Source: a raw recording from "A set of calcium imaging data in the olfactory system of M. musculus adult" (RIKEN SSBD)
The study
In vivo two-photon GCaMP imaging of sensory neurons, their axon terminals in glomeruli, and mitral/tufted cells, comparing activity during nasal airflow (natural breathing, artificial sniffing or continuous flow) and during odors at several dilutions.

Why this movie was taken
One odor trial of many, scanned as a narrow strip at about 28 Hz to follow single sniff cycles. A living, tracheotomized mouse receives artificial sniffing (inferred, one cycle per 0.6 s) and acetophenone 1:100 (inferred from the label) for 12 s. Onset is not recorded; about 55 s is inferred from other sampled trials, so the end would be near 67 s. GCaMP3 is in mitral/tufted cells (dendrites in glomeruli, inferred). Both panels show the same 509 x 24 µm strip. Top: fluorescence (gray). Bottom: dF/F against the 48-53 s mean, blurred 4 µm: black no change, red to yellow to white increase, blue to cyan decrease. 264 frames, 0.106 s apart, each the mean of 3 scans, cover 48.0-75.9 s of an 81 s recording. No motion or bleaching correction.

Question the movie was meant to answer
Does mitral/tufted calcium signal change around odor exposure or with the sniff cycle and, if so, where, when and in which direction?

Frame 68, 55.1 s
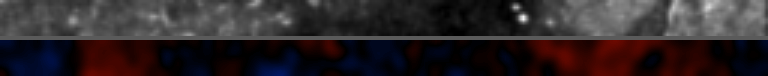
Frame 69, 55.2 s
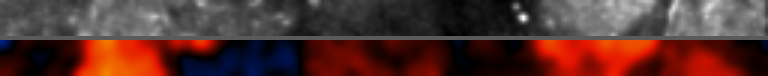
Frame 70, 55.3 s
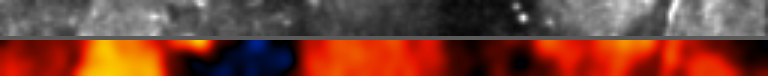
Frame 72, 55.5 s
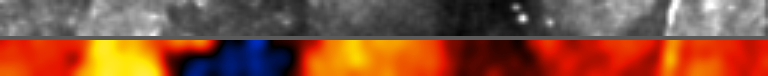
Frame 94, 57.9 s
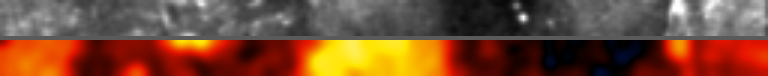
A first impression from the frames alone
The earliest responders are the ones that fall below baseline while odor continues; later responders stay excited. Seen: two territories rise steeply by 55.2 s (first-recruited, and early tufts across the dim stretch). These two alone later drop below their pre-odor level during the probable odor period, strongly in one and weakly in the other. The weakly labelled glomerulus (strong by 55.3 s), the end territory and outermost tufts (by about 55.5 s) and the quiet patch (from about 57 s) stay raised until about 67 s. Known: short latency often marks high receptor affinity, and olfactory receptor neurons can enter depolarization block or adapt strongly when strongly stimulated. Inference: at 1:100, the most sensitive receptor axons may fire one burst and then fall silent. That would remove both odor drive and airflow drive, and would explain burst, suppression, lost ripple and slow recovery with one cause. Six territories in one strip are few, so this is a hypothesis.

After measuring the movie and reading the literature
First glomerulus territories to respond do not last
In four repeats of one strong odor in one strip of one mouse's olfactory bulb, the two patches that switched on first did not stay on: one fell well below its resting level in all four trials, the other clearly in only two, while the patches that started later stayed above rest until the odor ended.

What could not be tested comes first. Every available movie is the same field at 1:100, so nothing here measures receptor affinity, concentration dependence or receptor-axon activity. The proposed cause stays a hypothesis.

Seven territories of mitral/tufted dendrites could be ordered. Two lead: the broad one at 364-424 um (G) and the 60-um one near 80 um (B). They lead in all four trials by five of six onset measures and in three of four by the sixth. B's lead over the next territory is 0.01-0.10 s, a frame or less, and a brief response is read as 0.01-0.08 s too early by fraction-of-peak measures. Absolute thresholds, free of the peak normalisation, keep B and G first.

Their fates differ. B bursts, crosses baseline near 59 s and settles at -22 to -30% during odor in four of four trials. G ends at -5, -6, -2 and +5%: transient in all four, clearly below baseline in two. A, C, E and I stay strongly raised and H weakly (+10 to +15%). So 'the earliest are transient' holds; 'the earliest fall below baseline' holds firmly for one territory. The rank relation gives exact p values from 0.03 to 0.12, for one field.

B's low state ignores odor offset. Neighbours fall by 0.13-0.17 units (main movie, A, C, D and E), B by 0.016-0.020, which is 1.05-1.40 times the step in the near-black stretch and so mostly diffuse light. Its sniff ripple drops to 4-10% of the pre-odor size afterwards. Against full silence, ripple in B during odor is still 1.2-1.7 times the dark-stretch value, and A, C and D also lose part of their ripple after odor.

Inhibition maintained by neighbours should lift when they switch off; it does not. Loss of sensory drive fits best, and glutamate imaging elsewhere ties mitral/tufted suppression to reduced input. Long inhibition or an after-hyperpolarization inside the bulb remains possible, and A's own undershoot after odor is compatible with it. Depolarization block is not favoured, because B stays low for eight seconds after odor.

Processing is an unlikely cause of B's undershoot: each frame averages three scans, the excerpt leaves out only the ends of the recording, drift is within 2 pixels, saturation is negligible, and E, H and I return near baseline. Averaging does limit the onset order, and the undetected detector offset makes dF/F scale approximate without changing sign. The excerpt also hides when B recovers.

That sensitive channels should be transient at saturating odor is already in print as a prediction. What is left is a small, repeated example.

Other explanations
1. Long-lasting inhibition or after-hyperpolarization within the bulb, set off by the early burst: 28%. For: it outlasts odor without needing active neighbours; A also undershoots after odor. Against: E has a larger fractional rise and no comparable undershoot; it must also remove the airflow ripple. Needs glutamate or axon imaging; untested.
2. Ongoing lateral inhibition from later-recruited glomeruli (PMC11908152): 12%. For: B falls as C and D rise. Against: no release at offset.
3. Imaging artefact or excerpt processing as the cause of B's undershoot: 5%. Drift within 2 px, saturation 0.05%, E, H and I return near baseline. Diffuse light hides part of the undershoot rather than creating it. For G, light floor and trial-to-trial drift are as large as the effect.
The latency/late-sign link, separately, being chance or measurement bias: about 45%. Evidence: 7 territories, exact p 0.03-0.12, lead within a frame, transience bias 0.01-0.08 s.

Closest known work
Nearest opened: PMC8059884 (passages). Same: glutamate input to mitral/tufted dendrites turns from sustained to strongly adapting at higher concentration; biphasic responses occur (3.5% of pairs); suppressed calcium goes with reduced glutamate; receptor adaptation is named as one possible cause. Differs: 2-4 s odors; no onset rank against late sign in the passages read. Left as new: only that onset rank may predict late loss, and that the low state ignores odor offset.
PMC8369031 (review, passages): states that the most sensitive glomeruli should be extremely transient because receptor neurons fire a few spikes and go silent at saturation; notes that most bulb imaging did not show this. The first reader's idea is in print there as a prediction.
PMC11908152 (passages): sensitive mitral/tufted glomeruli are more non-monotonic with concentration, acetophenone included; attributed to inhibition and stated not to be rapid adaptation. Concentration, not time.
PMC12236928 (passages): earliest glomeruli are stable across concentration and suppress later ones within a sniff; opposite direction, shorter timescale.
PMC4585128 (passages): 30 s odor lowers later responses for minutes, attributed to distal receptor-neuron adaptation; no sub-baseline signal in passages read.
PMC8474650 (passages): the bulb also contributes to adaptation. PMC4672005 (passages): mitral/tufted spiking after adaptation resembles lower concentration.
Not opened: PMC6666444, Lecoq et al. 2009, 'Peripheral adaptation codes for high odor concentration in glomeruli' (unavailable); by title and citations probably the closest of all.

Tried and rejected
Bin-level correlation (p about 1e-7) rejected as pseudoreplication; territory-level exact tests give p 0.03-0.12 depending on onset measure, so the 0.033 is not picked out. Unregistered regions made B positive in movie 11; registered it is -0.30. Deepening at odor offset in B and G mostly rejected as local, since F steps nearly as much. Simulated onset bias run and found comparable with B's lead over H. F and D left out of the order: F is near-black, D dips first with no clean onset. My first version called B's ripple 'little above the floor' during odor; it is 1.2-1.7 times the floor. Uniform subtraction of F is an approximation, because neighbours of B may add more light than F receives.

